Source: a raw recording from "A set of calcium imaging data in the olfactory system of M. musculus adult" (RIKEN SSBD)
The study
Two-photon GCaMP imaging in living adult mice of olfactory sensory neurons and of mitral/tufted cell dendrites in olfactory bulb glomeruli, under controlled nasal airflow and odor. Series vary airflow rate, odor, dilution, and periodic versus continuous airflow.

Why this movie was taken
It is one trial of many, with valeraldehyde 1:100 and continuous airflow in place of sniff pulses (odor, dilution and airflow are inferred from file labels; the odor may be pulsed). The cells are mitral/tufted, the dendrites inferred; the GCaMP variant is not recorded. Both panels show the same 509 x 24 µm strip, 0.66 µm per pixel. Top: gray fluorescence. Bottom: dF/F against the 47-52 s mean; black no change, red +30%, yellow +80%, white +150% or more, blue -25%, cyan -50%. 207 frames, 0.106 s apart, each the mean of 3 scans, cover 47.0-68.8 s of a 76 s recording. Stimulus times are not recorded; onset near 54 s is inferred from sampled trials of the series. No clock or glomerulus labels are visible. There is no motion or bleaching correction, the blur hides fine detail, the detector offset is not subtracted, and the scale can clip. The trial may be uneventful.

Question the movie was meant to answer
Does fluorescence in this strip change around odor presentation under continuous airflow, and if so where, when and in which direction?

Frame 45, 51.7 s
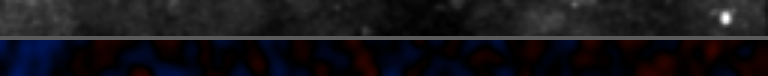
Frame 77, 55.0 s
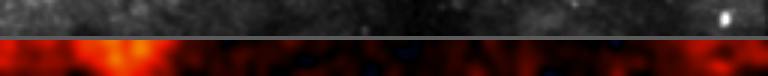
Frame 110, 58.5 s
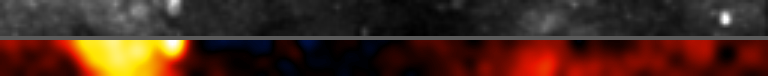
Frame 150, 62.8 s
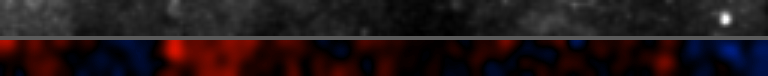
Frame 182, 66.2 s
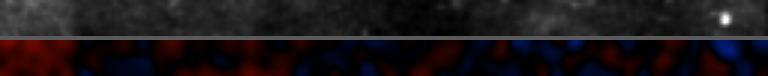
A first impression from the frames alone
Ten regular calcium bursts at about 1.6 to 1.7 Hz under continuous airflow, with abrupt start and stop. Seen: the kymograph shows ten bright bands separated by troughs only one or two frames wide. Successive trough spacings are about 5 to 6.5 frames (mean about 0.61 s), so the rhythm is regular within the frame quantization. It starts within about two frames, lasts about 6 s, stops after a full-sized cycle, and has no visible counterpart in this region before or after. Inference: something gates the rhythm on and off. Candidates are odor carried on a breathing cycle that airflow did not abolish, pulsed odor or airflow (a wrong 'continuous' label), or odor-triggered network bursting. Regular timing and full-sized last cycles fit an external pacemaker better than a decaying network oscillation, but do not prove it.

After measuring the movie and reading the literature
Smell response pulses ten times, steadily
In one trial, patches of a mouse's olfactory bulb brightened ten times in six seconds at a steady 0.6-second beat, probably because an odor reached the nose in pulses or breaths, although neither the odor, the airflow nor the breathing was recorded.

What cannot be tested comes first: this is one trial, with no sister movie, no airflow, valve or breathing trace, and no readable source paper. The rhythm is seen; its cause is inferred.

At about 54.5 s several bulb patches brighten and pulse for six seconds. The first reader's count holds: ten bursts in patch 1, nine troughs 5 or 6 frames apart, and ten onsets in 5 of 5 bright regions. Mean period in patch 1 is 0.597 s; onsets scatter 13-25 ms about a strict clock, at 1.65-1.66 Hz everywhere. The tenth patch-1 burst is full-sized, although patch 2 builds up over its first three.

The strip does not simply flash. Patch 1 follows patch 2 on the rise in 9 of 10 cycles and on the fall in 10 of 10. Mid-strip tissue moves opposite to patch 1 in 9 of 9 cycles, but dips below its own baseline in only 8 of 10, and beyond 2 SD in 6 of 10; against patch 2 it is about a quarter cycle off. Inhibition is thus possible, not shown.

Processing does not explain it. The patches are unsaturated in gray, no frames repeat, and the compact spot moves about a tenth of a pixel at this rate. Colour clipping flattens some patch-1 peaks, so I measured the gray panel. Averaging three scans passes 1.66 Hz almost intact and cuts an alias from 7.8 Hz to 0.23; such an alias would also reverse the fast-rise, slow-fall shape seen. The strip is an excerpt, so nothing is claimed beyond it.

A common clock that pulses the odor is favoured (0.80), as imposed pulses, a misread 'continuous' label, or breathing that still moved nasal air. The record itself warns that odor may be pulsed. In rats, continuous clean flow gave no slow rhythm in 27 of 27 trials, though odor was not tested there. The nearest known result is cells that gain a positive or negative breathing-rate oscillation only during odor; mouse sniff-locked calcium signals are also established.

Against this stand the label itself and the absence of any rhythm in the two main patches outside the odor window, though silent targets cannot show whether a clock is running. Weak uncorrected hints after odor in three other regions neither prove nor exclude one. A central or bulbar rhythm under steady odor keeps 13%.

The likely source, Iwata and colleagues 2017, was met only as a citation and may already plot this trial. The observation is solid; what would be new rests entirely on an unverified label.

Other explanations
1. Odor-triggered bulbar network rhythm under truly steady flow. For: label; no rhythm outside odor; opposed neighbours in 9 of 9 cycles; build-up in patch 2. Against: same rate in 5 of 5 regions, no visible frequency drift or damping; rat continuous flow gave none (no odor there). Probability 0.06.
2. Central respiratory drive revealed by odor under steady flow. For: common clock plus gating; a check's paper does not exclude a central source. Against: 75-300% bursts suggest sensory drive; no breathing trace. Probability 0.07.
3. Imaging artefact (motion, tissue pulsation, averaging). Against: 0.08-0.12 px centroid modulation, no duplicates, opposite signs in one field. An alias of 7.77 Hz would be cut to 0.23 by three-scan averaging and time-reversed, yet bursts rise faster than they fall (e.g. patch 2 +1.55 versus -0.62 per frame). Probability 0.02.
4. Other or mixed causes (for example steady odor with altered breathing plus circuit resonance). Not separable here. Probability 0.05.
Separate question, mid-strip dimming: inhibition is one reading; lower out-of-phase drive on a raised baseline is another, because only 6 of 10 dips pass 2 SD. In-phase blur from the patches would add light, so it does not explain the opposition.

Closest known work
Nearest: PMC3432043 (opened): freely breathing anesthetized rat; cells without slow oscillation acquired a positive or negative respiratory oscillation during odor. Same: odor-gated rhythm with opposite signs. Differs: single-cell intracellular, natural breathing. What is left as new is only the 'continuous airflow' label, which is unverified.
PMC3027679 (opened): rat, double cannulation; continuous clean air gave no slow rhythm. Same: nasal flow versus bulb rhythm. Differs: electrophysiology; odor under continuous flow not described in passages read.
PMC3610170 (opened): mitral/tufted GCaMP2 in mice; regular breathing and individually discernible fluorescence changes under anesthesia. Differs: mostly wide-field, 0.79 Hz mean, breathing measured.
PMC7378796 (opened): two-photon sniff-locking, 2-4 Hz quoted for anesthetized rodents. Differs: breathing measured.
PMC6597857 (opened): inhalation-locked excitation and suppression with 0.25 Hz artificial inhalation; cites more suppression at 2 Hz. Differs: imposed single sniffs.
PMC8059884 (opened): latency differences between glomeruli in glutamate signals. Differs: reporter.
PMC13330860 (opened at citations only; otherwise abstract): human bulb theta rhythm. Differs: human, electrical.

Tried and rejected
Pacemaker continuing in the responding patches outside odor: not found, within stated limits. Far-left has non-specific pre-odor power, larger near 1 Hz. Shared cycle-by-cycle jitter between regions: inconclusive; correlations ran from -0.75 to 0.91, below frame resolution. Compact spot: noisy, not a clean oscillator. My earlier 'near-antiphase to the patches' was too wide: it holds against patch 1, not patch 2. Saturation, clipping, duplicates, motion and aliasing: none explains the train.

